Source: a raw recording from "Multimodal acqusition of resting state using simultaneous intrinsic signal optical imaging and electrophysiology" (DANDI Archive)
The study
35 sessions recorded sensorimotor cortex of two anaesthetised squirrel monkeys at rest, pairing dye-free imaging of the cortical surface with a 32-channel linear electrode array, so that spontaneous blood-related fluctuations can be compared with local neural activity.

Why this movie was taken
It is one session of that collection, not chosen for its content, and may be uneventful. Adult male monkey W, 6 years old; recording site motor/premotor; no stimulus. Left: a still, contrast-stretched reference photo of surface vessels, repeated in every frame. Right: change in reflected 630 nm light; mid-gray is no change, darker usually more deoxygenated haemoglobin, brighter less, a slow and indirect sign of neural activity. Fixed contrast, -0.036% to +0.036%. Single cells are not resolved. Harsh black-and-white speckle is likely glare, the electrode or noise. The clip covers 0 to 159 s in 160 frames, about 1 s apart, each averaging two raw frames (1274-1593 of 1810, taken at 2 per second), with 0.7 px smoothing. The authors' processing apparently kept only slow fluctuations; no motion correction was added. Scale not recorded; the view may be rotated or mirrored. The electrode trace is not shown and no structures are labelled.

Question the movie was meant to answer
Does reflectance of the resting cortical surface change over time, and if so where and how?

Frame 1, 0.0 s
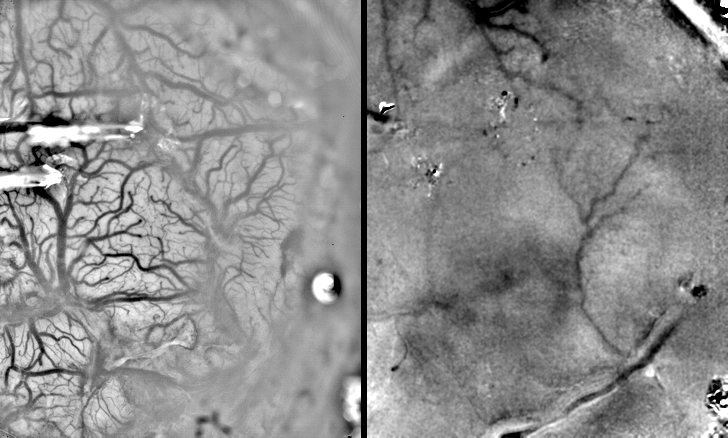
Neurons, astrocytes and blood vessels work together in this patch of monkey motor/premotor cortex. Arteries on the surface feed penetrating arterioles and capillaries, and veins collect the blood. When local neurons become more active, they use more oxygen, and within seconds arterioles normally dilate and usually deliver more oxygen than is consumed, washing out deoxyhaemoglobin. At rest, spontaneous neural activity, arousal, breathing and vessel-wall rhythms can all drive such swings. The recording asks how these slow blood signals vary over the cortex, for comparison with the electrode's neural record.

The cortex is already uneven at this first moment. A broad patch of tissue beside the branching vessel is darker than its surroundings, consistent with more deoxyhaemoglobin or greater blood volume, while tissue across the vessel and below the patch is paler. The branches converging on one trunk are dark along their length and match a vessel tree in the reference photo; they are probably veins carrying deoxygenated blood, though the map alone cannot prove it. The broad band they approach has paired dark and bright edges, which could reflect slight displacement as much as blood change. One frame cannot show whether the dark patch is growing or fading, or whether neurons caused it.

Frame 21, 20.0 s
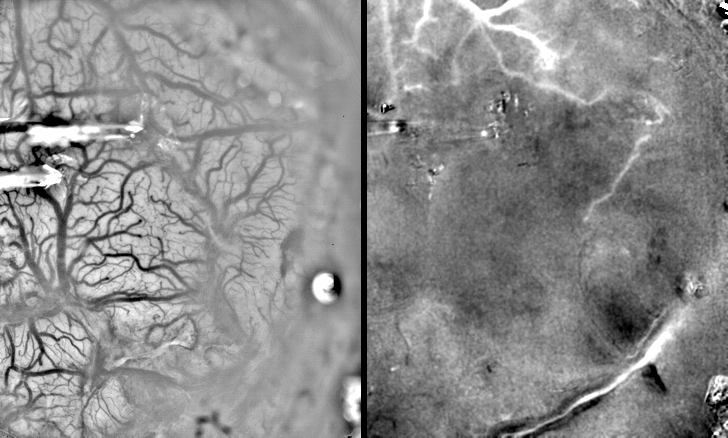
The cortical vessels swing from a more deoxygenated or blood-filled state toward the opposite, but not all at once. The central branch and its trunk are darkest near 3 s. The branch clears by about 8-9 s, darkens faintly again around 14-17 s, then turns pale from 18 s, whereas the trunk stays slightly dark and only approaches neutral at 20 s, perhaps because other tributaries dilute the change. The upper tree stays dark until about 10 s, then reverses, one side branch leading.

The original dark tissue patch fades by about 5 s, but a dark streak returns lower in central cortex at 7-11 s. Tissue above it is palest around 12-15 s, then darkens again as the vessels brighten. Cortex between the upper tributaries is palest near 9 s, about 10 s before the branch brightens. If these vessels are veins, better-oxygenated capillary blood may reach them late, but that delay is long for simple local drainage; narrowing vessels are an alternative. A new dark patch beside the broad band may reflect local oxygen extraction or blood pooling.

The reversal shows that the map reports change, not resting oxygenation. Neural, systemic or vasomotor causes remain possible.

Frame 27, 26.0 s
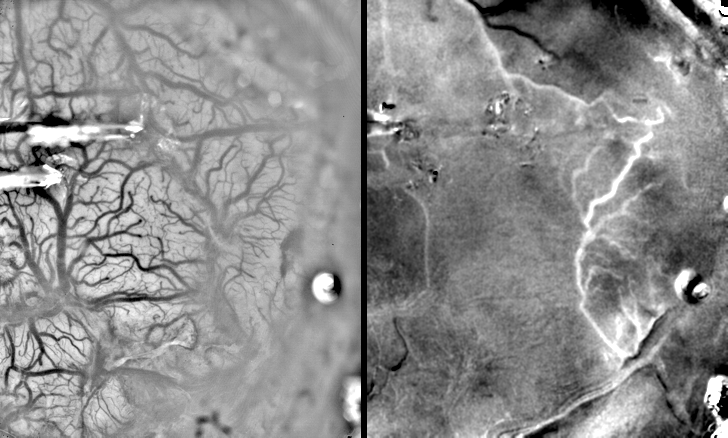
The cortical veins, if that is what they are, become better oxygenated territory by territory rather than all together. The trunk below the central branch brightens from about 21 s, and its side tributaries emerge with it over 22-24 s, all strengthening to 26 s. This supports the earlier dilution idea: the trunk may have lagged until its other tributaries also carried less deoxyhaemoglobin. The dark patch beside the broad band shrinks as bright vessels cross it, though tissue between many tributaries stays dark, consistent with draining blood and local capillaries being out of phase.

The upper tree is already turning back. Its leading side branch fades, then goes dark by 24-26 s as surrounding tissue darkens, probably through renewed deoxygenation or blood filling, while the vessel running toward the central branch stays bright. Local vasomotor or neural timing probably sets these offsets. The field-wide average hardly moves, as if a shared component had been removed in processing, so this map cannot judge a uniform systemic swing. Slight displacement is growing at the round glare spot, but tributaries of many orientations brightening alike argues against motion alone.

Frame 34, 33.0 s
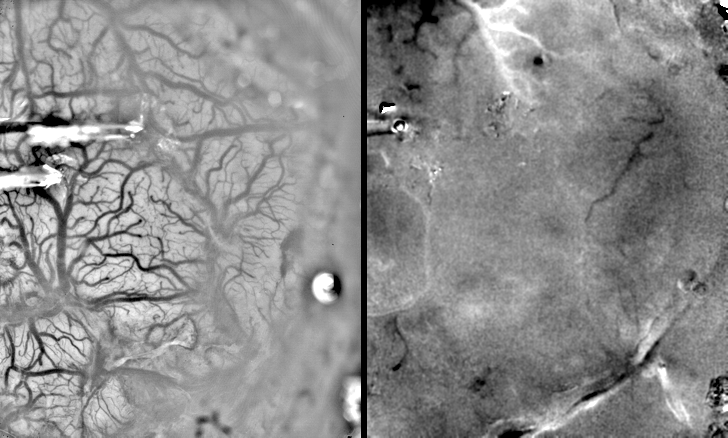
The central vein, as it probably is, swings back from better-oxygenated to more deoxygenated blood, again from upstream to downstream. Its upper branch fades from 27 s, is near neutral at 30 s and is darkest around 32 s. The trunk below stays pale longer and only reaches neutral by about 32 s, as expected if it mixes blood from several territories. Tissue between the tributaries was already dark while they were bright, and now vein and neighbouring tissue are dark together. This fits deoxygenated capillary blood reaching the vein seconds later, although a rise in blood volume could look similar.

The upper tree moves the opposite way: its dark side branch clears by 30 s and is bright by 31-33 s, while cortex and small vessels beyond its trunk darken. Regional vasomotor or neural control could time the territories differently. Their opposite signs are weaker evidence, because the near-constant field average suggests that a shared signal was subtracted, which can itself force anticorrelation (described for brain imaging in PMC4923135). Along the broad band, edge changes remain suspect, because the glare spot's displacement signal also shrinks.

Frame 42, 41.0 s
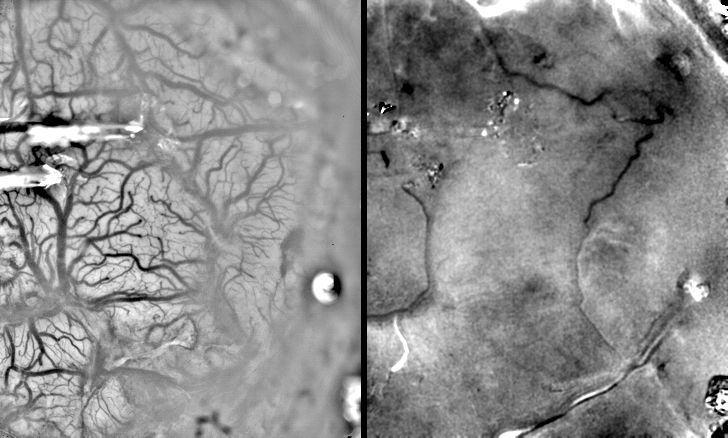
The central vessel loses its dark signal and then regains it more strongly. It fades to near neutral by 36 s, when only its tangled upstream end is dark. Darkness then runs down it, filling its upper length by 40 s. From about 38 s a second vessel also darkens, from the tangle toward the upper tree, whose bright branches have faded. A separate vessel near the electrode side turns from pale to dark as a short neighbour brightens.

Cortex around the tangle is dark too at 38-41 s, so deoxygenated blood draining from there in both directions could explain this. Dilation spreading along an artery wall is an alternative, since more blood also darkens 630 nm. Paler cortex beside the path does not count against a vein, which carries blood from its source past tissue it does not drain.

Beside the trunk, a compact tissue patch darkens around 36-38 s, then pales while the lower trunk darkens by 41 s, which again fits delayed drainage. The glare spot and broad band also reverse, so some displacement is likely there, but it poorly explains continuous darkening along a winding vessel.

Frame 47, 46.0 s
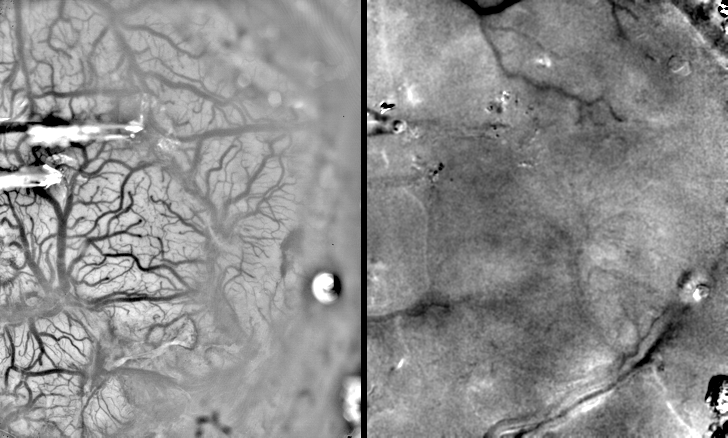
The cortical surface vessels clear from their upstream ends, as expected if a pulse of deoxygenated blood is draining away. The tangle and the adjoining part of the central vessel fade over 42-44 s, and the upper branch is near neutral by 45-46 s, with a faint trace in the trunk below. The vessel toward the upper tree also loses its tangle end first, while its far stretch stays dark and the large vessel it joins turns from bright to dark over 43-46 s. The vessel near the electrode behaves similarly: it clears to slightly pale while its collecting trunk stays dark. Darkening and clearing in the same order supports veins, although constriction following dilation along an artery remains possible.

The tissue reverses too: central cortex darkens as cortex beyond the electrode pales. These territories are on different local timings, but if a field-wide signal was subtracted, as the steady average suggests, their opposite signs cannot rule out a shared systemic swing. If the drainage reading is right, the central veins should darken again within seconds.

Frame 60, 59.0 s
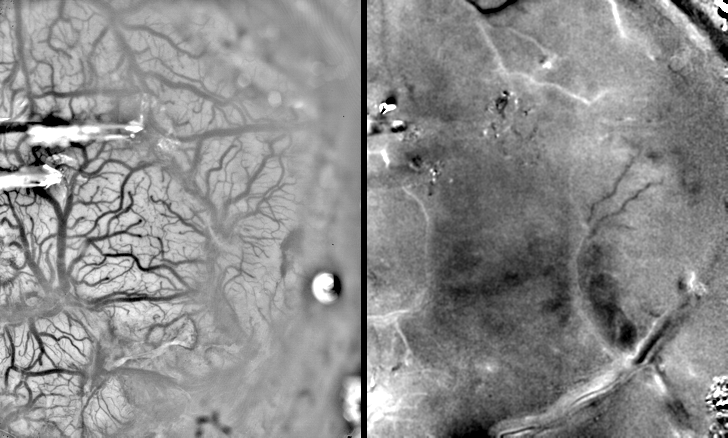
The cortex here clears a tributary-rich venous territory while neighbouring tissue becomes more deoxygenated or blood-filled. My prediction that the central vessel would darken again was only briefly met: its upper part and a loop of fine tributaries darken around 48-50 s, but the vessel then turns pale along its length by 55 s and stays so. Meanwhile a sharply bounded strip of tissue along one side deepens from 52 s to 59 s, and broader central cortex darkens across the vessel. Two branches joining its upper end also darken from 55 s. The trunk may therefore be carrying better-oxygenated blood from other tributaries; if it drains these branches and tissue, it should darken next.

The upper tree shows the clearest drainage-like order: its far branches turn pale at 52-55 s, the rest by 57-59 s, while the large vessel it joins remains dark. The electrode-side vessel and its collecting trunk also become pale. Different territories thus reverse on different clocks, favouring local control. The broad band's edges still suggest some displacement.

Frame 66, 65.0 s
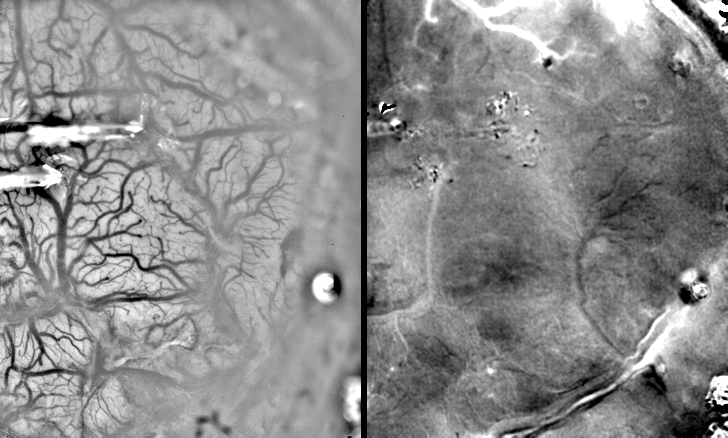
The central vessel now darkens as predicted, which strengthens the case that it is a vein draining the tissue beside it. The adjoining strip fades from its upper end from about 60 s and is nearly gone by 64 s. Meanwhile darkness enters the vessel where its two dark branches join at 61-62 s and extends down most of its length by 65 s. Deoxygenated blood leaving local capillaries and mixing into the vein would give this order, though dilation spreading along an artery is not excluded.

The large vessel collecting the upper tree turns from dark to bright over 61-63 s, several seconds after the tree's branches cleared, again as drainage predicts.

Central cortex across the vessel darkens to a peak near 61-62 s, then fades; a compact patch below it follows about a second later. Such confined, staggered swings suggest local neural or arteriolar control. The glare spot and broad band reverse together, so displacement probably contributes there.

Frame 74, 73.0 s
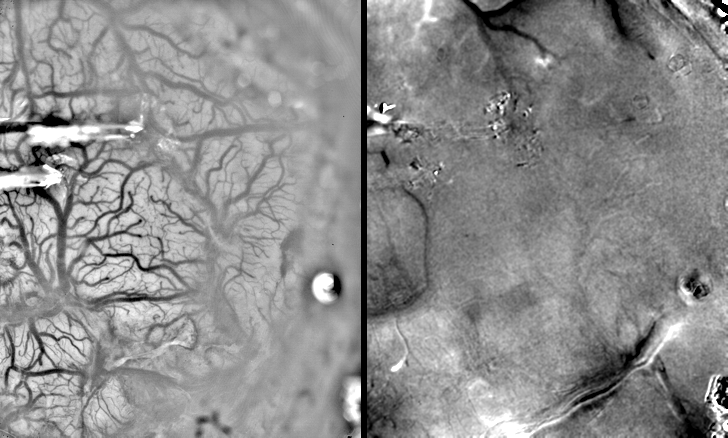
Two tributaries near the electrode carry different blood, and their streams run side by side in the vessel they form. From about 66 s one branch turns dark while the other stays pale; below their junction a dark stream and a pale stream share one lumen at 67-69 s, until the whole width is dark by 70-72 s. Smooth flow after a venous confluence gives this pattern, whereas dilation of an arterial wall should change the full width, so the electrode-side vessel is very probably a vein. Its collecting trunk and the cortex on one side darken with it.

Beside the central vessel, cortex between the tributaries darkens to a peak near 67-68 s and fades by 72-73 s. Its upper branch has already turned pale at 66-68 s, followed by the lower branch at 69-70 s, and the central vessel then clears. If these branches mainly drain this tissue, they should darken after it; otherwise blood from farther upstream dominates.

In the upper tree, darkness runs from the large vessel along the side branch at 71-73 s, its tip last. Alone, this outward order fits arterial dilation, but parallel light and dark streaks in the large vessel at 70-71 s suggest streaming there too, and displacement may contribute.

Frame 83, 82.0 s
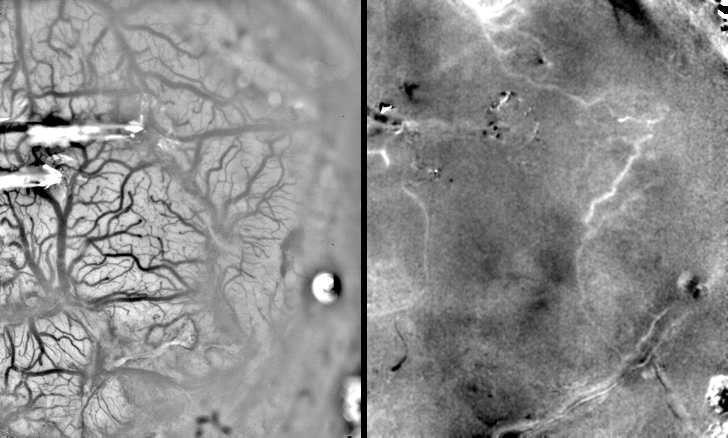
The central vessel does not darken after the tissue beside it, so it is not simply draining that tissue. Instead, it turns pale from its tangled fine end at 78-79 s, and the change extends into the trunk by 80-82 s. A vessel running from the tangle toward the upper tree pales by 80-82 s too. Better-oxygenated blood draining from the tangle both ways fits, because both vessels widen away from it and their blood need not follow the cortex they pass. An artery narrowing along its length would also look pale, but the streaming in the electrode-side vessel shows that veins in this field can change on their own clocks.

The upper tree's stem clears before its still-dark side branch; by 82 s the large vessel is strongly bright. The electrode-side vessel fades gradually from dark to pale, while its short neighbour does the reverse, turning dark by 76-77 s. Central cortex darkens from 79 s, deepest beside the pale trunk at 82 s, probably from rising deoxyhaemoglobin or blood volume. These swings differ in timing between territories, but a systemic swing shared by all of them may have been subtracted from the map. Displacement near the broad band remains likely.

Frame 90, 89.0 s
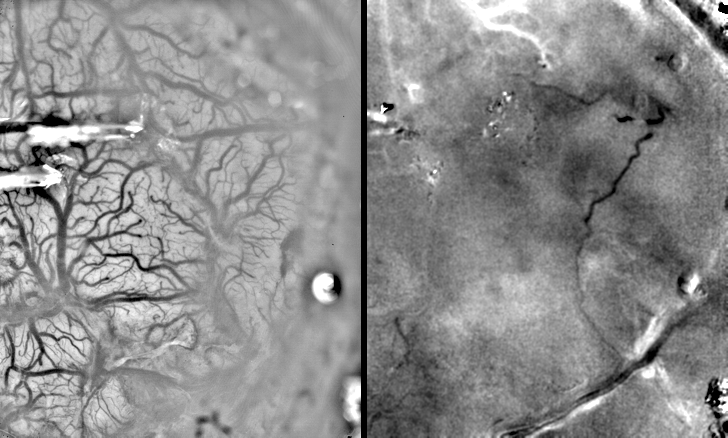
The central vessel reverses from its tangled end: its pale signal fades there over 83-84 s, the tangle is dark by 86 s, and darkness reaches the junction by 87 s and the trunk toward the broad band by 88-89 s. The vessel running from the tangle toward the upper tree darkens too. Deoxygenated blood draining from the tangle explains this best. The darkening is narrow and almost unbranched, while fine side tributaries stay pale, as expected if only the tangle's capillary bed is sending darker blood. Below the junction the dark line fills only part of the trunk's width, with paler signal beside it, which fits a stream joining blood from other tributaries. Arterial dilation is less likely but not excluded.

Central cortex darkens to about 84 s, then clears from below and is pale by 89 s, while a compact patch beside the upper branch darkens. The upper tree's side branch becomes strongly pale as the electrode-side vessel fades to neutral. Regional control still fits, although reversal at the glare spot and broad band indicates displacement there.

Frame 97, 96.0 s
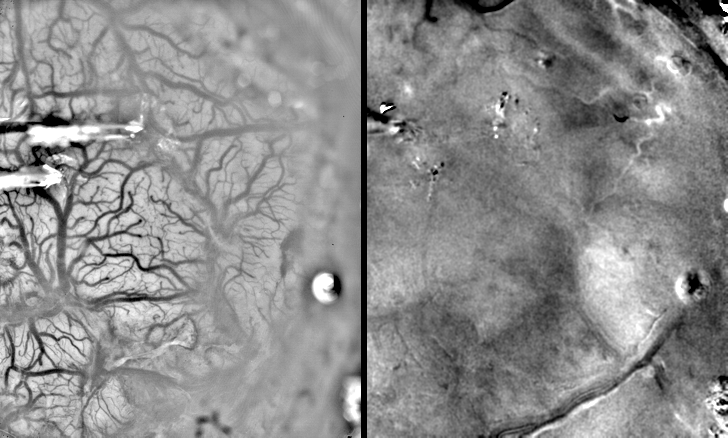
The central vessel clears as it darkened, from its tangled end: the tangle fades by 91-92 s and is pale by 94 s, the upper branch is near neutral by 94-95 s, and both are pale by 96 s. The compact patch beside that branch is darkest around 90-92 s, just as the branch starts clearing, so the branch is probably not simply draining it.

Cortex enclosed between the trunk and broad band pales strongly by 94 s, including a core still dark at 92 s, and stops sharply at the trunk. Across it, central cortex does the opposite, palest near 92 s and darkening beside the trunk by 96 s. The trunk meanwhile keeps only a faint dark line, narrower than the vessel, which fits a last stream of deoxygenated blood from the upper branch. An artery that dilated first and then oxygenated its territory remains an alternative. If the trunk drains the enclosed cortex, it should itself turn pale soon.

The upper tree's large vessel and side branch reverse to dark by 94 s, on yet another regional clock. The glare spot also reverses, so displacement remains likely near the band.

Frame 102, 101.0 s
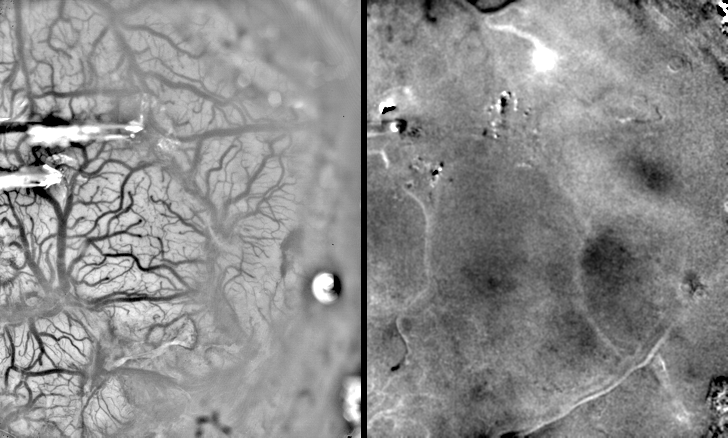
The trunk itself changes little while the cortex on both sides of it reverses. Its line looks dark against pale enclosed cortex at 96-98 s and pale against darkened cortex by 100-101 s, but its own level stays near neutral throughout. It therefore neither passes nor fails the drainage test set last time; mixed venous blood from several tributaries would hold steady in this way. The upper branch, pale at 96-98 s, fades toward neutral by 101 s. The band and glare spot also reverse, so displacement may add to the trunk's line.

Central cortex darkens against the trunk, peaks around 98-99 s and shrinks to a compact remnant. The enclosed cortex across the trunk darkens about two seconds later, while another compact patch appears near the tangle at 100-101 s. Such focal, staggered changes probably reflect local oxygen use or arteriolar control.

The electrode-side vessel likewise holds a slightly pale level as the pale tissue beside it fades, so its line emerges by contrast. The upper tree's side branch turns pale at 97-98 s and brightens intensely toward its tip while the large vessel stays partly dark; glare may exaggerate that tip.

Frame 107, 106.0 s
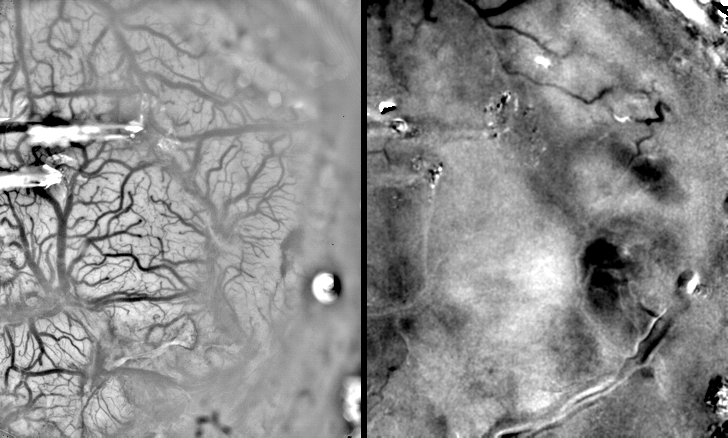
Neighbouring cortical territories separate further into opposite states. Cortex enclosed by the trunk and broad band darkens to about 103-104 s, probably from local deoxygenation or blood filling, while central cortex across the trunk pales steadily to 106 s. Fine tributaries turn pale inside the enclosed patch at 105-106 s as its core begins to break up, so better-oxygenated blood may already be entering its venules.

The compact patch near the tangle peaks around 103-104 s, then shrinks. A fine vessel linking it to the tangle becomes dark, the vessel from the tangle toward the upper tree darkens from 103 s, and the upper tree's side branch reverses to dark by 105-106 s. Venous drainage predicts such darkening as the patch clears. The darkness does not run down the central vessel's lower branch, so the patch's blood probably leaves toward the upper tree, or is diluted below. In other cortex, arterial dilation can spread upstream from active tissue, so hyperaemia remains possible.

The trunk stays near neutral and looks pale only against the dark enclosed cortex; if it drains that cortex, it should darken next. The glare spot and band suggest renewed displacement.

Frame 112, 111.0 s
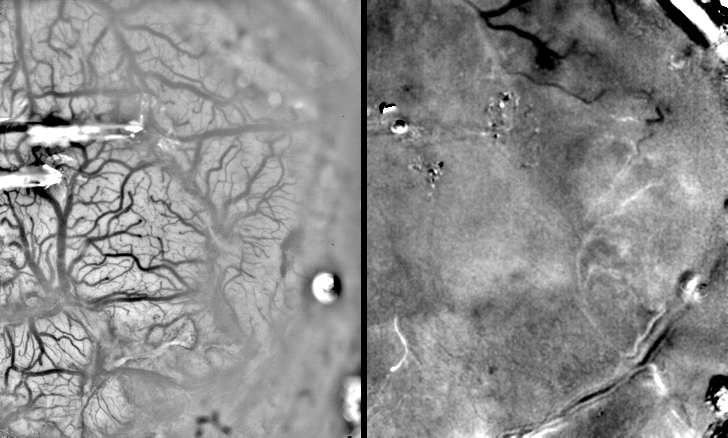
The neighbouring territories lose their opposed states together, unlike the staggered reversals before. The dark cortex enclosed by the trunk and broad band clears fastest over 107-109 s, leaving a faint upper remnant by 111 s, while pale central cortex fades toward neutral and its lower part turns slightly dark. Blood redistribution or a common slow neural or vasomotor rhythm could link them, but subtracting a field-wide average would also tie opposite territories together, so the shared timing is weak evidence.

The compact patch near the tangle also clears, and fine vessels crossing it turn pale from 108 s, converging toward the still-pale trunk. Better-oxygenated blood entering venules fits. The trunk has not darkened 7-8 s after the enclosed cortex peaked; inflow from these pale branches could mask its share of darker blood, so drainage of that cortex is not yet shown or excluded.

The upper tree's side branch stays strongly dark while its large vessel begins to fade, and the fine vessel below the tangle loses its darkness. On the electrode side, a short vessel brightens sharply from 108 s as its longer neighbour fades, so local control persists too.

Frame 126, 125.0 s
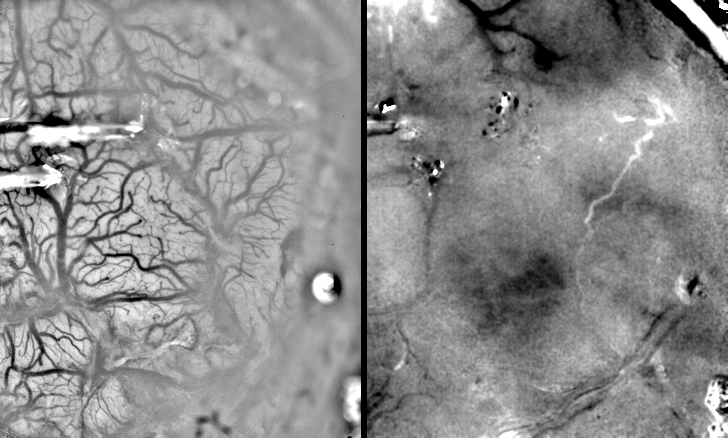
The central vessel runs through another full swing, again starting upstream. Its pale signal fades by 113-114 s, and by 116 s the trunk is slightly dark and the upper branch looks dark against still-pale tissue. The branch turns pale by 118 s while the trunk stays dark, and by 125 s the branch and tangle are strongly pale but the trunk only faintly so. The trunk thus darkened over 10 s after the enclosed cortex peaked, a loose match for drainage.

A strip of cortex beside the branch darkens from 120 s to about 123 s, and the tributary leaving it is dark too. The bright signal drops sharply where this tributary joins, so its deoxygenated blood is probably diluting the trunk, as expected at a venous junction.

Central cortex darkens to a peak near 123-124 s. The upper tree's large vessel clears by 116 s and is dark again by 122-123 s with surrounding cortex. The bright short neighbour of the electrode-side vessel loses its signal by 125 s, while the electrode-side vessel itself stays faintly dark. These separate clocks again favour local control.

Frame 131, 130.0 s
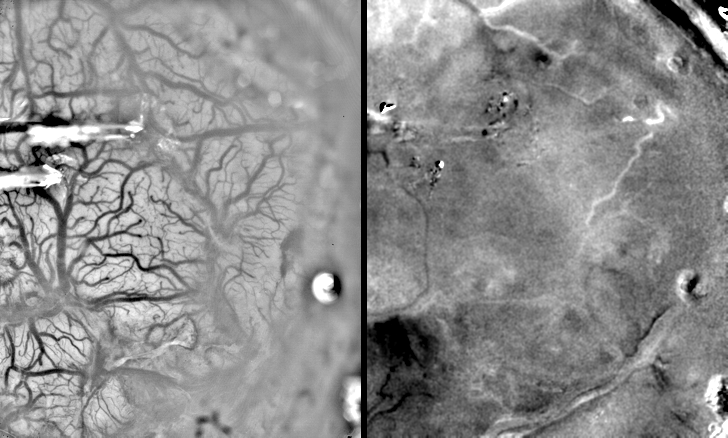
Two cortical territories trade states: central cortex recovers from its dark swing while cortex beyond the electrode-side vessel's collecting trunk rapidly loses oxygenation or fills with blood. The central patch fades over 127-129 s, leaving small pale islands by 130 s. A vessel crossing it turns pale from 126 s, before the tissue clears, so it probably does not simply drain that tissue; it may carry blood from elsewhere, or be an artery narrowing. The new patch starts darkening at 126 s and is intense by 129-130 s. Its darkness stops near the trunk, opposite paler cortex, and includes a vessel whose tip had been pale. Such confinement suggests local oxygen use or arteriolar dilation.

In the upper tree, a thin pale line appears partway along the side branch at 127-128 s and reaches the large vessel only by 129-130 s. This inward order fits better-oxygenated blood draining from the branch into the large vessel, not outward arterial narrowing. As the strip beside the central branch clears, its tributary turns pale too, and the trunk brightens slightly to about 128 s before fading, consistent with less dark blood joining it.

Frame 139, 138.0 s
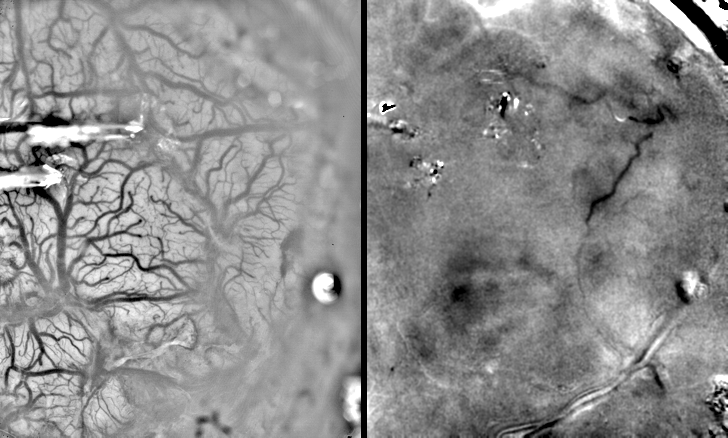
The central vessel's upper branch reverses from better-oxygenated to deoxygenated or blood-filled, and this time nearby tissue leads. Its pale signal is nearly gone by 132-133 s, as diffuse cortex around the tangle darkens; the branch is dark by 134 s and strongly so by 136-138 s, while that tissue partly clears. This tissue-then-vessel order fits venous drainage; the narrow, almost unbranched path would then mark blood coming mainly from the tangle's bed, though arterial dilation is not excluded. Darkness drops sharply at the junction, leaving only a faint line in the trunk, perhaps through dilution by paler blood from the enclosed cortex, which brightens by 137-138 s.

The dark patch beyond the electrode-side collecting trunk fades steadily. Central cortex pales to about 133-134 s, then a compact focus darkens and is joined by neighbouring areas by 138 s. Paler tissue separates it from the fading patch, so this is probably a new local response, from oxygen use or arteriolar dilation, rather than spread. The vessel from the tangle toward the upper tree also darkens. Band and glare-spot reversals still suggest displacement.

